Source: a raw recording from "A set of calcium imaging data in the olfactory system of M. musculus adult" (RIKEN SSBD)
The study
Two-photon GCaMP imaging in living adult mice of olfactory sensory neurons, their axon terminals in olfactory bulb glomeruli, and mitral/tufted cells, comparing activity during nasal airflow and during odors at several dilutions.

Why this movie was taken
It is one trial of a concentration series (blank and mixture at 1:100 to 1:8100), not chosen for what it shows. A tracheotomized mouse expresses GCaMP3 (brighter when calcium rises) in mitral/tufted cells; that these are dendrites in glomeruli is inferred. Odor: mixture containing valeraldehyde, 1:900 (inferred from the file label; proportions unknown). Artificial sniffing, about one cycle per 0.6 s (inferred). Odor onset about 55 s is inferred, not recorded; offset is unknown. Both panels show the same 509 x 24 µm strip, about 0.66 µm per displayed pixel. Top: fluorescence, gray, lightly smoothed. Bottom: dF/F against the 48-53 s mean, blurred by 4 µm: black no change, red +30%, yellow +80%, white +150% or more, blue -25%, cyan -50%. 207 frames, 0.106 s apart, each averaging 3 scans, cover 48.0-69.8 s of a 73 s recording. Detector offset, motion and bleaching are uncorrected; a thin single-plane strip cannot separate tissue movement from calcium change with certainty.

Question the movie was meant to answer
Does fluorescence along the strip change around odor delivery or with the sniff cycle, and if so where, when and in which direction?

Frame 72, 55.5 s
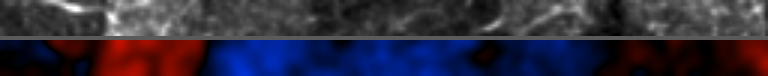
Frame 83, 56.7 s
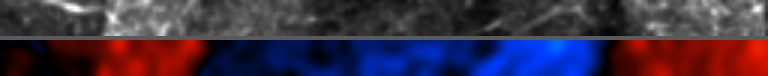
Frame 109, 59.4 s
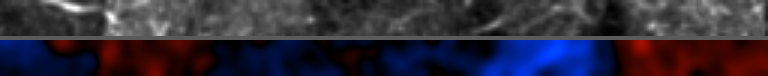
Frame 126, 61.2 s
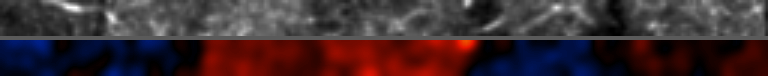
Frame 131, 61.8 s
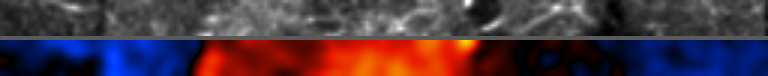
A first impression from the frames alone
Rebound does not scale with preceding suppression, and starts after suppression has already lifted. The branched processes are suppressed most (about 22%) and longest, yet overshoot only to about 16-21%. The sustained domain, suppressed by at most about 19%, had returned to near baseline by 59.3-60.4 s and only then, near 60.8 s, rose to about 45%. Simple post-inhibitory rebound should follow release directly and should usually grow with the depth of inhibition. The gap of more than a second suggests that a second event, probably odor removal or returning sensory input, triggers the excitation.

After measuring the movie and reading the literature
Odor-dimmed smell-circuit patches flare at odor's end
In all four odor trials from one mouse, brain patches that dim during a smell rise about six seconds later, probably when the smell stops; the patch that flares most had regained its average brightness by then, but its sniff-by-sniff flicker was still weak and mistimed, so ordinary rebound on release is not ruled out.

Not testable here: no valve times, one odor duration, no sensory-input or voltage recording. Odor end as trigger is inferred; mechanism is untested. Everything rests on one mouse, one strip, and one trial at each of four dilutions.

During the odor some patches brighten and others dim. The first reader saw that the branched processes, dimmed most, overshoot least, while the central domain regains baseline and only then flares. Decoding confirms this: at 1:900 the branched region goes from -19% to +11%, the central one from -11% through -1% to +37%. In four of four odor trials the central domain flares above its earlier trend; in the one blank it does not.

The break comes 6.0-6.2 s after the central domain's onset in all four trials, across 81-fold dilution. Strongly excited patches exist in two trials and shut off around then. Odor removal is therefore likely. Regional timing is looser in the weakest trials: the branched region breaks 0.85 s before the central domain at 1:8100 and 0.65 s after it at 1:2700.

The step from 'lifted suppression' to 'not simple rebound' fails. Just before the flare the central domain's sniff-locked amplitude is about half of baseline in four of four trials (48 of 48 bins; blank 3 of 12). What remains is delayed: its lag grows during the odor to 114-177 degrees, then resets around the flare, while the blank stays within 4 degrees. A recovered average can thus be delayed excitation over persisting suppression; that is inference, and pooled pixels may mix cells. The branched region never reached baseline before its rise.

Nor does the missing depth-size relation exclude rebound: depth relates negatively to final level but weakly positively to jump size, and an additive offset compresses depths.

Against this reading: the sniff-following domain at 1:100 shows no excess over trend, and in the blank it loses amplitude and steps +6.6 at 60.8 s. The branched region at 1:2700 half-recovers at 59.0 s. At 1:8100 sniff amplitude may recover after the flare begins.

Movement is unlikely. Three-scan averaging and blurring apply equally to the blank and cannot create the event; pooling could combine two cell groups.

The nearest work, PMC3578271, shows bulb OFF responses tracking odor duration and inhibited cells with variable rebound; PMC6662826 measures mitral/tufted off-responses. PMC8059884 links mitral/tufted suppression to reduced input. The source paper was not found and may report the phase shift. What remains is the split, in one domain, between recovered mean and weak, delayed sniff signal before an offset flare.

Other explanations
1. Post-inhibitory rebound or release at odor end (about 40% as a main contributor). For: in D, sniff-locked amplitude is below baseline and delayed until the event in 4 of 4; E rises directly from suppression in 4 of 4. Against one common gain: depth versus final level in 8-µm bins of C-E has rho -0.63, -0.43, -0.32, -0.40 (1:8100 to 1:100). But depth versus jump is 0.01, 0.09, 0.25, 0.40 (neighboring bins not independent), so neither result is decisive.

2. Recovering or overshooting OSN input (about 40%, not exclusive of 1). For: normal sniff phase and amplitude return around the rise. Against: not measured here.

3. Delayed or growing odor excitation alone (about 10%). For: lag grows in D and C during odor; C is +15.8% before the event at 1:100 and its later level needs no second event. Against: D breaks from trend in 4 of 4, timing does not follow concentration, and phase resets to baseline.

4. Airflow or valve change without odor (about 6%). For: blank C steps +6.6 at 60.8 s, near its maximum of 6.8. Against: blank D steps 2.2, E 2.5, and phases do not shift.

5. Motion, focus, bleaching, display or averaging (about 2%). Against: sub-pixel shifts, preserved texture, opposite signs side by side, repeats.

6. Additive offset distorts depth: real; at 1:900 zeroing display black gives D -29 then +98, E -38 then +22. Order survives, the depth gap narrows.

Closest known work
PMC3578271 (opened): nearest. In vivo mouse bulb; OFF calcium responses in juxtaglomerular neurons whose latency follows odor duration (three durations); INHIBITED cells are tonically active, resume at odor end, and 4 of 7 show rebound firing of variable size; of 91 responding glomerular regions 11% INHIBITED and 2% OFF. Same: suppression, offset-linked rise, variable rebound. Left as new: M/T label, dilution series, and the split between D's recovered mean and its weak, delayed sniff signal.
PMC6662826 (opened): mitral/tufted off-responses shaped by EPL interneurons; no sniff-phase analysis in passages read.
PMC8059884 (opened): M/T calcium suppression nearly always matches reduced glutamate input; no offset rebound in passages read.
PMC11908152 (opened): suppressed and suppressed-to-excited M/T glomeruli across concentration; no off response in passages returned.
PMC3610170 (opened): apparent offset responses from sniff bursts in awake mice; paced sniffing here makes that unlikely.
PMC6882960 (opened): rebound after odor, anterior olfactory nucleus.
PMC7335155 (opened): mixture antagonism in OSNs; no offset result in passages.
PMC4672005 (opened): M/T responses to concentration and adaptation; no odor-offset result in passages.
PMC8275716, PMC4219419 (opened): no match for the terms.

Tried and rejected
Rejected: movement or focus; repeated frames and saturation; slow drift explaining D's rise; a blank step in D or E; phase cancellation within D as cause of the low amplitude (coherence across bins 0.94-0.98); a period error as cause of the phase shift (period refitted per trial, phase returns near zero after).

Unfavorable or mixed: blank C loses amplitude (8 of 8 bins, ratio 0.70) and steps +6.6, so C's amplitude loss is not evidence. C's phase lag of 67-104 degrees is absent in the blank. E at 1:8100 recovers to ratio 0.70 before the event and lies close to the lowest baseline window (4.4 against 4.8), so its late suppression there is weak. E half-recovers at 59.0 s at 1:2700, before the event. Region A also loses sniff amplitude in 1:2700 and 1:900. Hinge fits are unreliable for small changes; some reach the search limit. The sliding amplitude window (1.8 s) cannot order amplitude recovery and rise within about 1 s; at 1:8100 amplitude seems to recover after the rise begins.

Processing: 3-scan averaging attenuates fast detail but acts equally on baseline and blank; the excerpt ends at 69.8 s, hiding full recovery; 4-µm blur and pooled single-plane regions can mix cells, so D's delayed and suppressed parts may be different cells.

